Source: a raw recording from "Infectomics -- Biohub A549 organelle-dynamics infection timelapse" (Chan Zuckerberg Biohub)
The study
Live human lung adenocarcinoma cells (A549) carrying fluorescent reporters are filmed over time on Mantis, a combined label-free and light-sheet microscope, either uninfected or after adding Zika or dengue virus. The collection records how organelles and cells behave during infection. For this marker pair the listed conditions are uninfected (well B1, 9 fields) and dengue (well B2, 9 fields).

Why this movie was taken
It is one field of well B2, dengue virus at MOI 5, not chosen for what it shows. Top panel: fluorescence, green = H2B (nucleus), magenta = CAAX (plasma membrane). Bottom panel: label-free phase of the same field, one plane. No channel shows which cells are infected. 44 frames, 28.1 min apart, 4 to 24.13 h after infection, taking the archive's 'hours post perturbation' as the first frame; 0.182 µm per pixel. Frames 2 and 6 are empty and shown black. Fluorescence is a projection that may not span the cells' whole depth, shown at gamma 0.7 with fixed contrast; the brightest parts can saturate. Bleaching, drift and focus are uncorrected. Fields of one well can overlap, so they are not independent replicates.

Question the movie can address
How do the nuclei, plasma membranes and overall appearance of cells in a dengue-exposed well behave over this period, and does this differ from uninfected fields?

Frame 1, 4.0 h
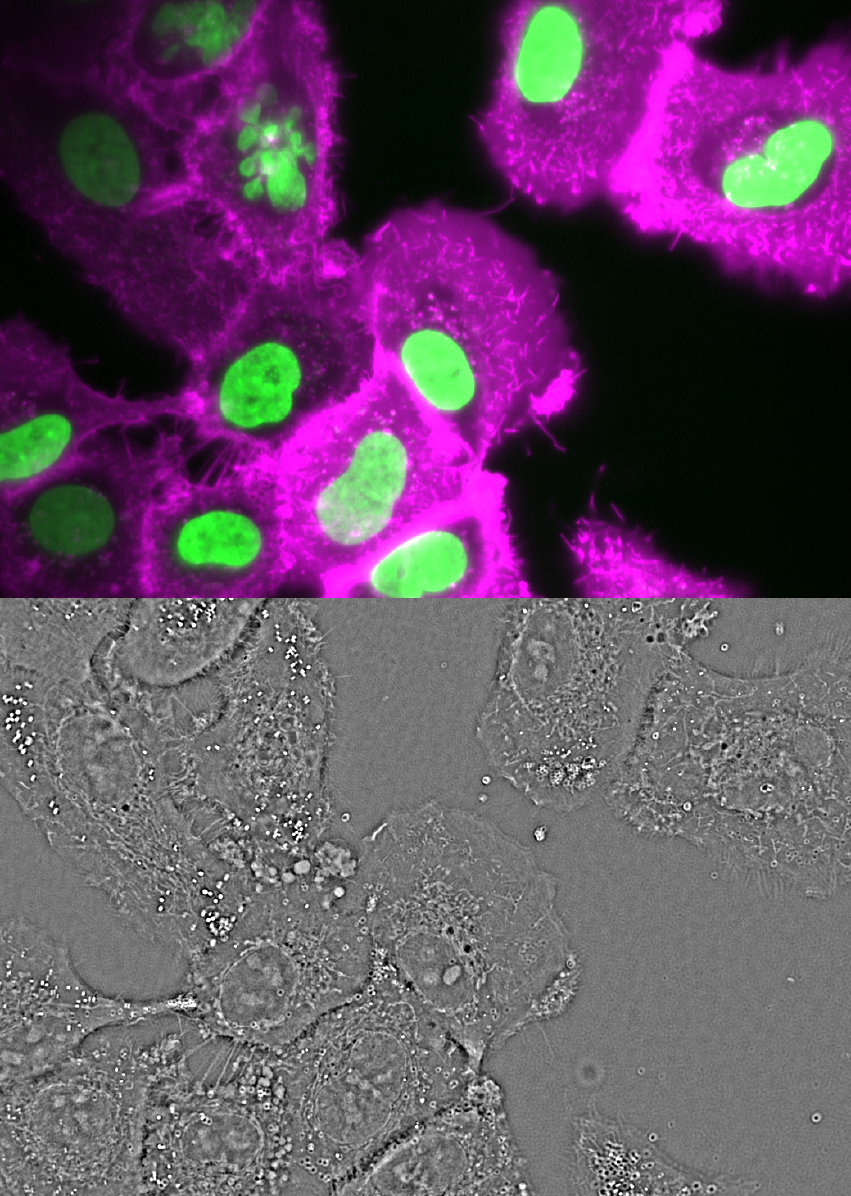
These A549 cells are flat lung epithelial cells that attach to one another in loose islands and crawl into open space. H2B marks their chromatin, and CAAX marks the plasma membrane plus some internal membrane. Dengue enters such cells by endocytosis and is known to translate and copy its RNA on remodelled ER, with new virions usually appearing after roughly half a day or more. The film therefore asks whether that largely cytoplasmic programme eventually alters nuclei, cell edges, division or survival. Nothing here identifies infected cells, and MOI 5 does not guarantee that every cell is infected.

At 4 h the cells look healthy and well spread. Most keep smooth oval interphase nuclei with nucleoli visible in phase. CAAX outlines short surface protrusions, probably microvilli and filopodia, and perinuclear puncta that are probably endosomes or Golgi-derived vesicles. One cell in the central island spreads a broad lamella into free space, while thin fibres still link some neighbours. Reporter brightness varies widely, most likely from unequal expression.

Two cells at the upper left have nuclei split into many lobes. At least the fully visible one remains flat and attached, which favours an earlier faulty mitosis over apoptosis, and probably predates any viral effect.

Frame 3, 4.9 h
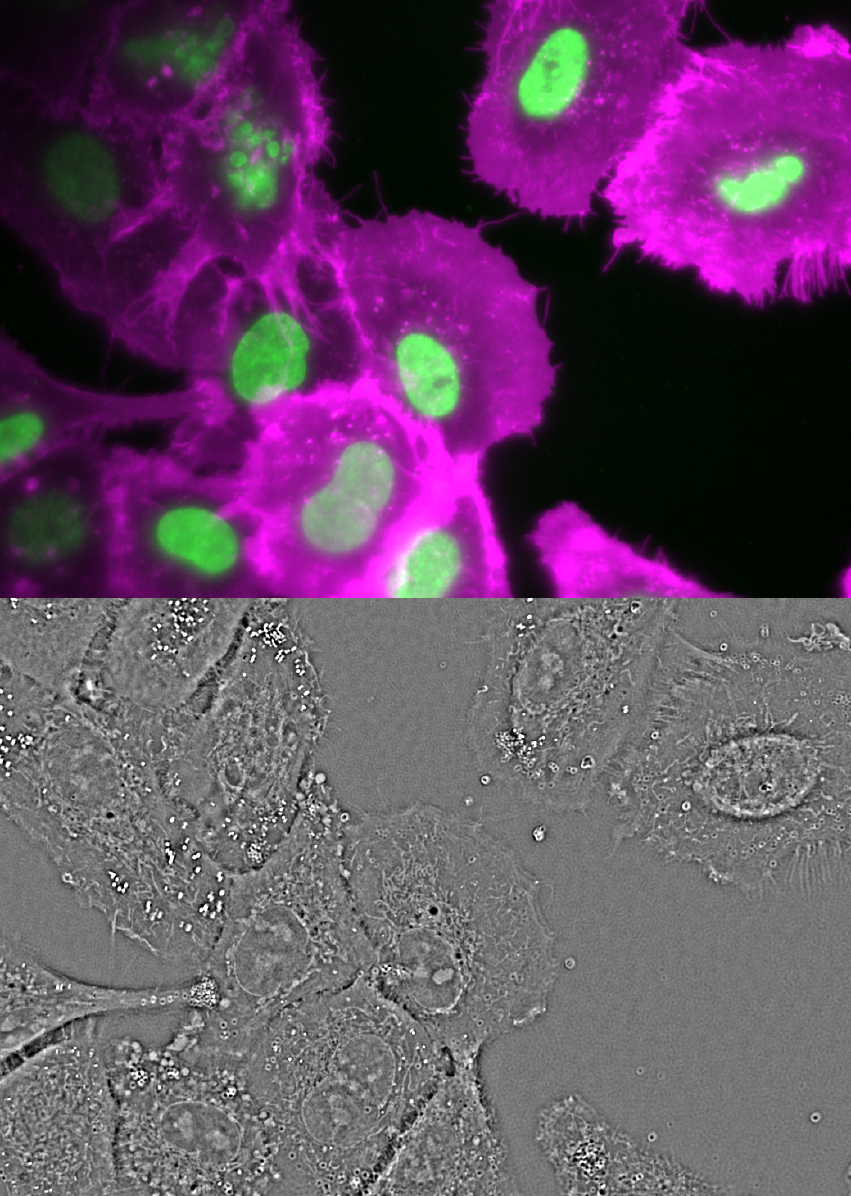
The cells keep crawling and remodelling their contacts, with no visible death. In the island, the smooth-nucleus cell just above the one with the notched nucleus has pushed upward between its neighbours, carrying its nucleus about 5 µm while the notched nucleus stays put. The fan of fine fibres below it has gone, leaving the cell at the left edge with a thicker tapered tail. The broad lamella has stalled rather than advanced: its bright lateral ruffle has disappeared and its free edge has drawn back slightly, as normal protrusion-retraction cycles would produce. Fewer dorsal protrusions appear on it, but a focus change could explain that.

The upper-right cell changes most. Its H2B becomes more compact and irregular inside a sharply outlined, granular oval in phase, while fibres fringe its edge. This is possibly early mitosis; nuclear shrinkage or tilt remains possible, since the cell is still spread. The dim nucleus at the lower left has also turned mottled, perhaps early chromosome condensation.

The multilobed cells remain attached, supporting an older mitotic fault over apoptosis. Nothing here points specifically to dengue.

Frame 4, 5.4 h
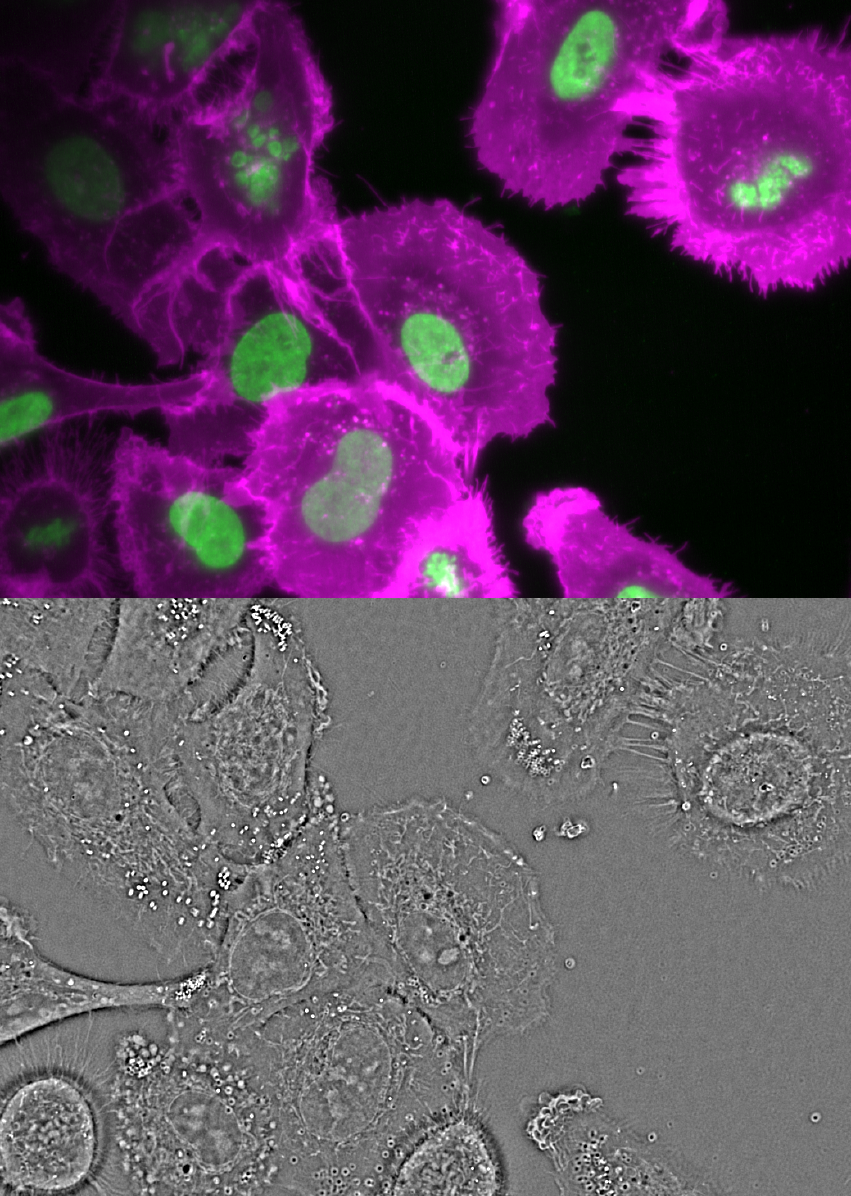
At least two, probably three, cells have entered mitosis, so these cells can still cycle at this early stage in the dengue-exposed well. At 4.9 h the cell at the bottom of the central island still had an oval interphase nucleus, while the lower-left cell's dim nucleus was already mottled, with nucleoli no longer clear, probably prophase. Both have now rounded into thick granular domes, with retraction fibres marking their former spread edges. H2B has condensed into a small bar in the lower-left cell, near a metaphase arrangement, and into a clumpy mass in the other, probably prometaphase. Such rounding normally follows adhesion disassembly, cortical actomyosin tension and osmotic swelling.

The upper-right cell's chromatin is clumpier and its margin has pulled from its neighbour, leaving taut fibres between them. This strengthens the mitosis reading over simple nuclear shrinkage, but no aligned plate is visible.

Gaps have opened at contacts around the multilobed cells, which remain attached. Three mitoses in one small field could be chance, and nothing ties them to virus.

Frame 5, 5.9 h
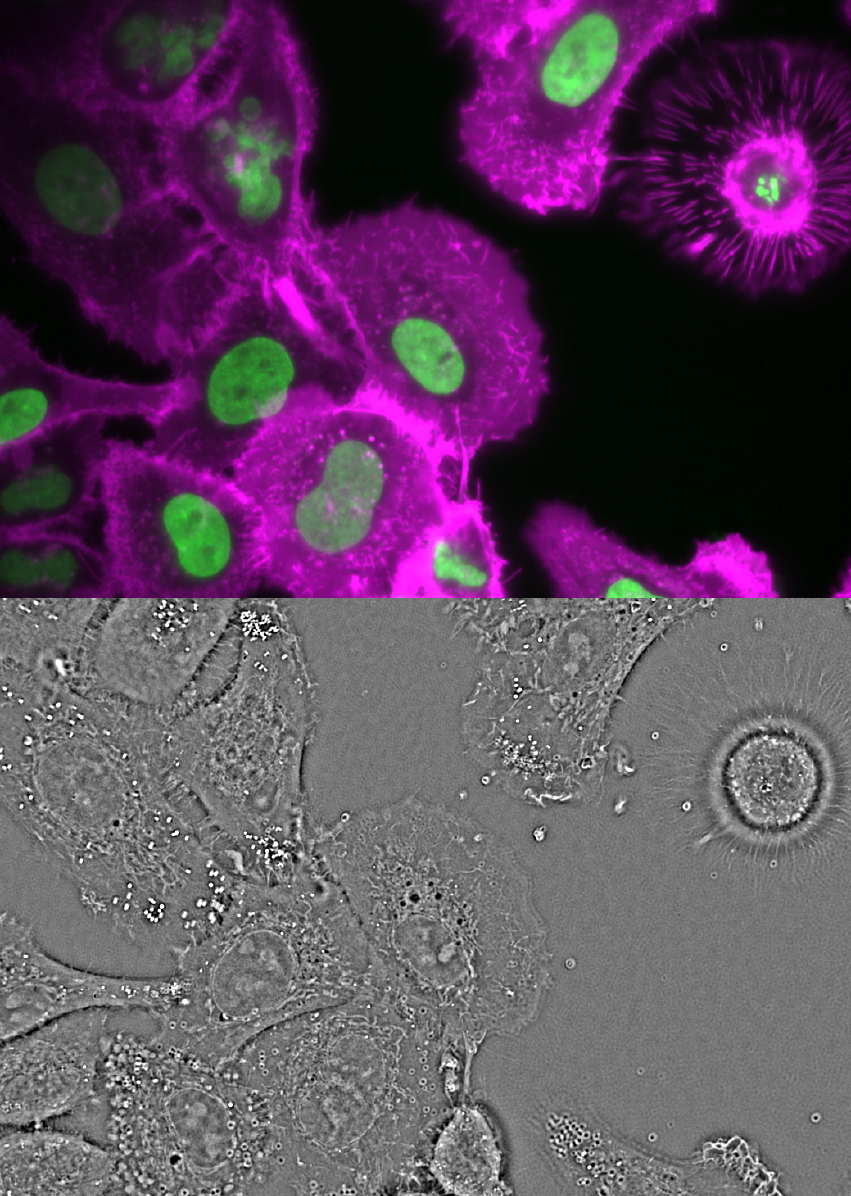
The lower-left cell has divided: where its metaphase-like bar stood, two flattened neighbours now each hold a broad H2B nucleus, with CAAX marking the boundary between them. Chromosome separation, cleavage and at least partial nuclear rebuilding therefore fitted within one 28-minute interval, so this cell passed the spindle checkpoint without obvious delay.

The cell at the bottom of the island is now smaller, with a compact chromatin bar. It could be one telophase daughter with its sister out of view, or a tilted metaphase plate.

The upper-right cell has rounded completely, leaving radial retraction fibres over its former footprint. Its smooth, bleb-free body favours mitosis, but its H2B is reduced to a few small clumps. The projection may miss chromosomes in this tall cell; chromatin collapse during early death remains possible.

The lower-right cell has lost its ruffle at one end and ruffles at another site, suggesting protrusive activity shifted. Nothing here is attributable to dengue.

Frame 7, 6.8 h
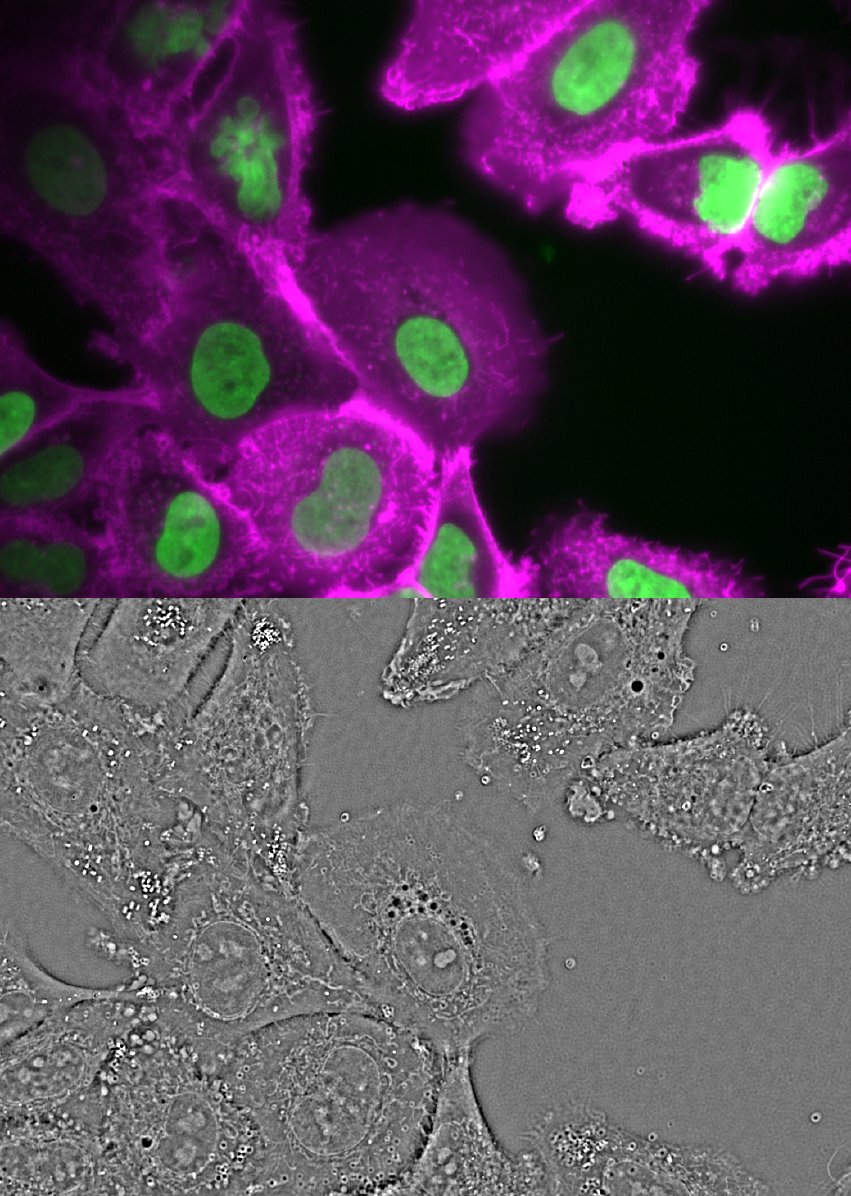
The upper-right cell has completed mitosis during this roughly 56-minute gap. Two daughters now lie side by side with full, bright H2B nuclei and a straight CAAX-rich boundary between them, probably newly formed membrane and close cell contact after cleavage. They have largely respread, though knobbly, bleb-like edges suggest that cortex and adhesions are still settling. Their broad, indented nuclei fit chromatin decondensing after mitosis. This corrects the earlier possibility of early death: the few H2B clumps at 5.9 h were probably only part of the chromosomes in a tall cell.

The cell at the bottom of the island has also flattened, with a rounder, less compact nucleus and a tapered arm reaching its neighbours. That favours a daughter leaving mitosis over a tilted metaphase plate.

At the top, a cell extends a ruffled front into open space. In the broad-lamella cell, dark droplets beside the nucleus stand out more, possibly lipid droplets, but focus could account for this. Division still proceeds, with no sign attributable to dengue.

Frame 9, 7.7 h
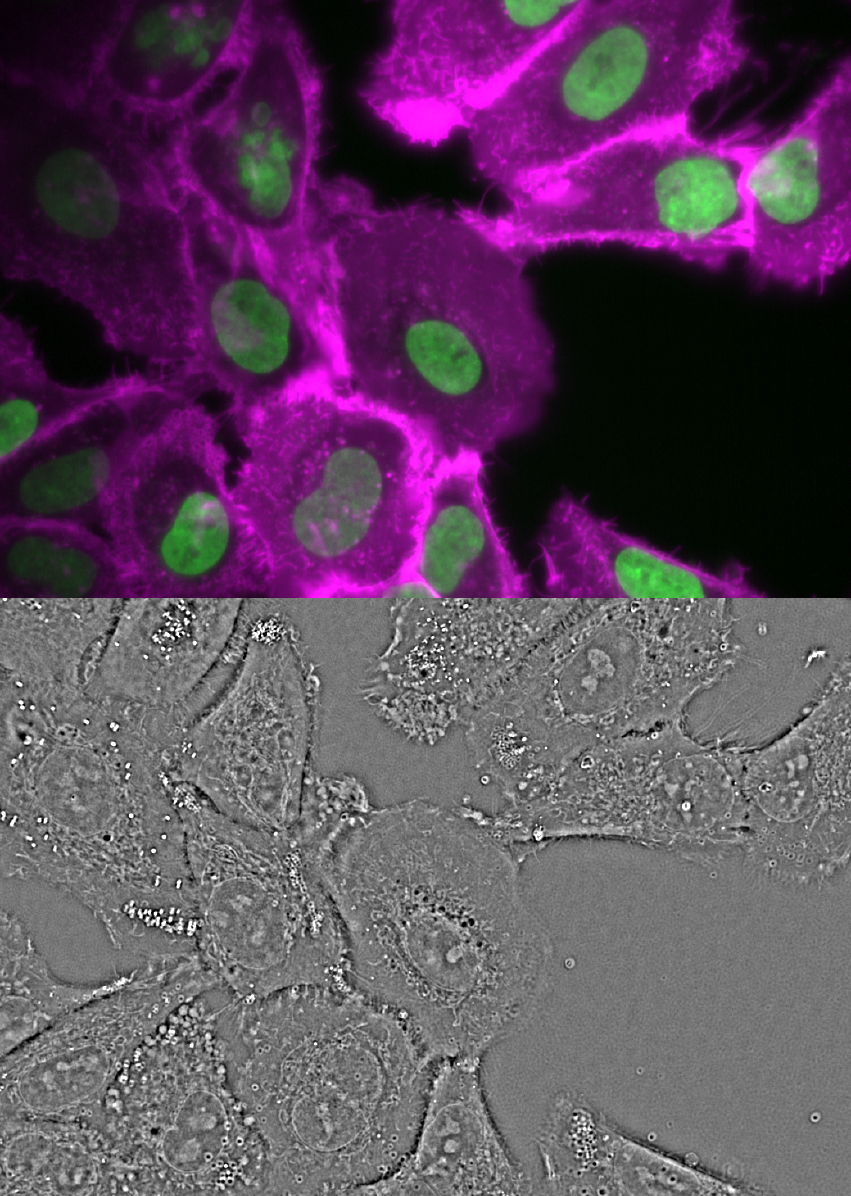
The upper-right daughters are finishing their return to interphase and rejoining the sheet. Their knobbly lower margins have smoothed and their H2B nuclei are rounder and less intense, with nucleoli now visible in phase. That fits chromatin decondensing and nucleoli reassembling, although flattening would also dim a projected nucleus. The left daughter first narrowed its knob-tipped end toward the broad-lamella cell, then met or overlapped that cell's margin by 7.7 h. Its free edge is now a taut, shallow arc, probably held by contractile actin between adhesions; whether a stable junction has formed is unclear.

In the island, the smooth-nucleus cell has withdrawn from its lower-left neighbours, carrying its nucleus several micrometres upward and opening a gap. At the top, the advancing cell's smooth front has become a thick, spiky clump, so its protrusion has probably partly folded back. The broad-lamella cell's droplets look smaller, which focus could explain.

The multilobed cells remain attached, and no death or dengue-specific change is visible.

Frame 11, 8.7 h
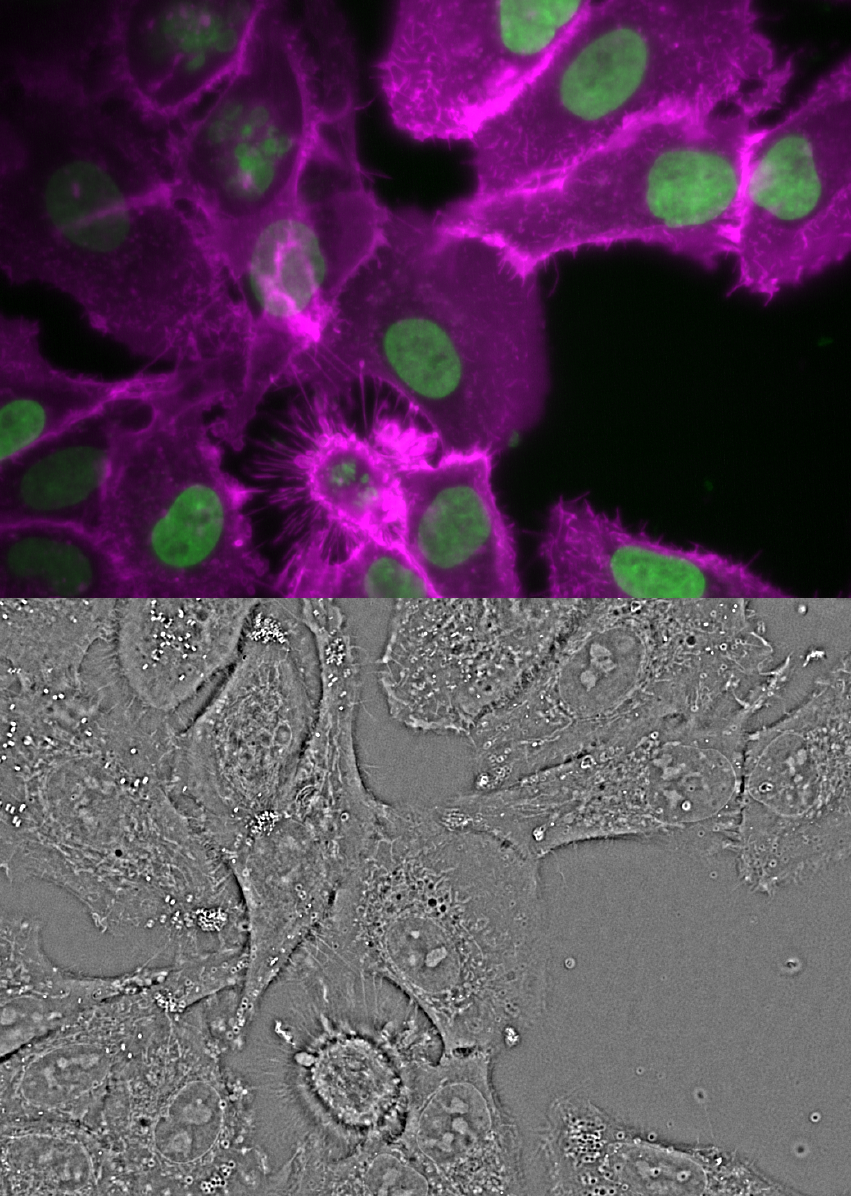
The cell with the notched nucleus has entered mitosis, so cells here still pass into M phase past 8 h. At 7.7 h it was spread, with a smooth interphase nucleus. By 8.2 h it had rounded into a smooth dome, its H2B resolved into condensed chromosome clumps, probably prometaphase, and CAAX-rich retraction fibres anchored it to its old footprint. By 8.7 h its visible outline is smaller, its cortex is knobbly and only a few H2B clumps show. The upper-right cell looked similar before dividing successfully, so a tall cell partly outside the projection is plausible, as is anaphase with polar blebbing. Early death cannot be excluded; the next frames should decide.

The smooth-nucleus cell keeps migrating upward, its nucleus leading and a tapered tail behind. A membrane fold or overlapping neighbour now crosses its nucleus. At the top, the spiky clump has flattened into a broad front, so that retraction was temporary. The left upper-right daughter now overlaps the broad-lamella cell. Nothing points to dengue.

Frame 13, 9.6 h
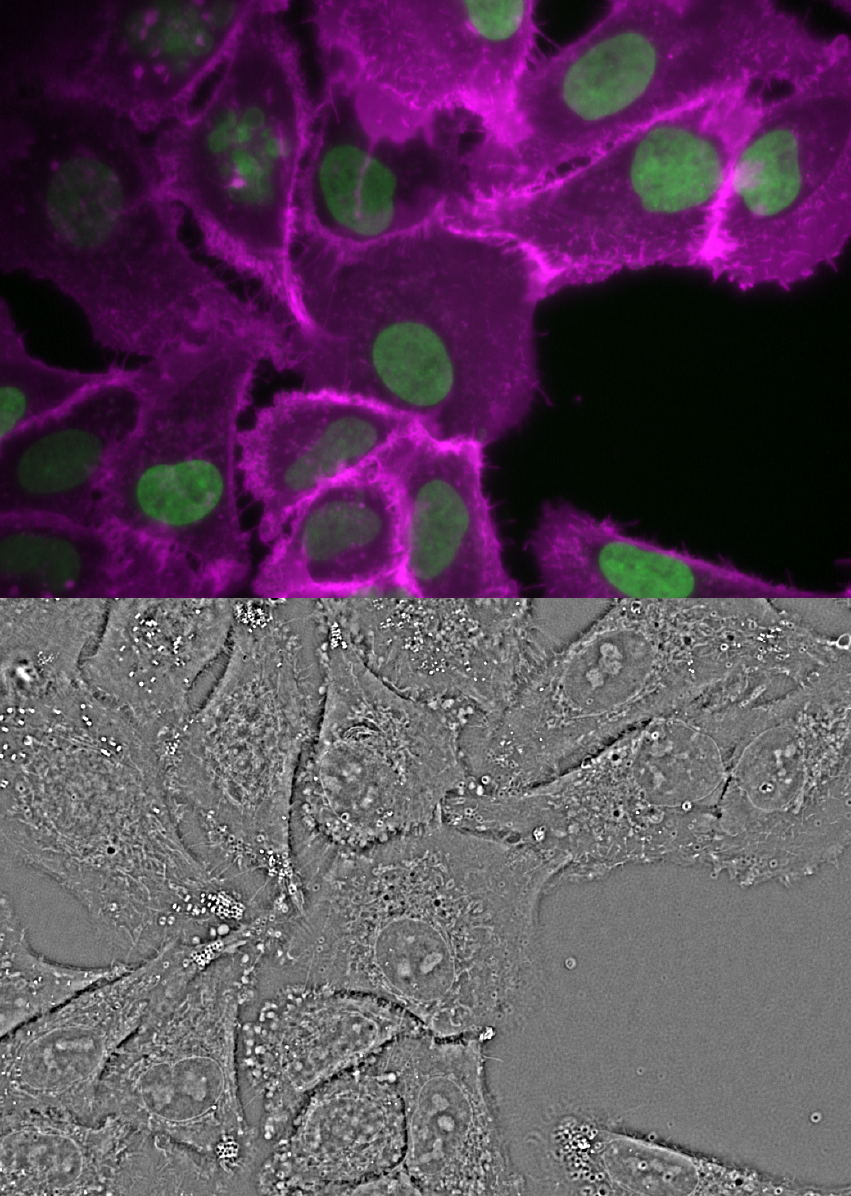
The notched-nucleus cell has divided, which settles the doubt at 8.7 h: its few H2B clumps were chromosomes partly out of view, not early death. By 9.1 h, two cells lay over its former footprint. One was already spreading with an oval nucleus, while the other was still round with a compact H2B block. By 9.6 h both are flat, with broader nuclei and a CAAX-rich boundary between them. The daughters therefore respread at different rates, perhaps because of unequal adhesion or crowding. The outer daughter's knobbly edge suggests its cortex is still settling.

The smooth-nucleus cell has moved its nucleus about one nuclear length toward the top of the field. Its tail persisted at 9.1 h but is gone by 9.6 h, probably after rear adhesions released and actomyosin pulled it in. The top cell meanwhile pushed a rounded protrusion into the gap, which has now largely closed, so the two cells meet or overlap.

The multilobed cells remain attached. No death or dengue-specific change is visible.

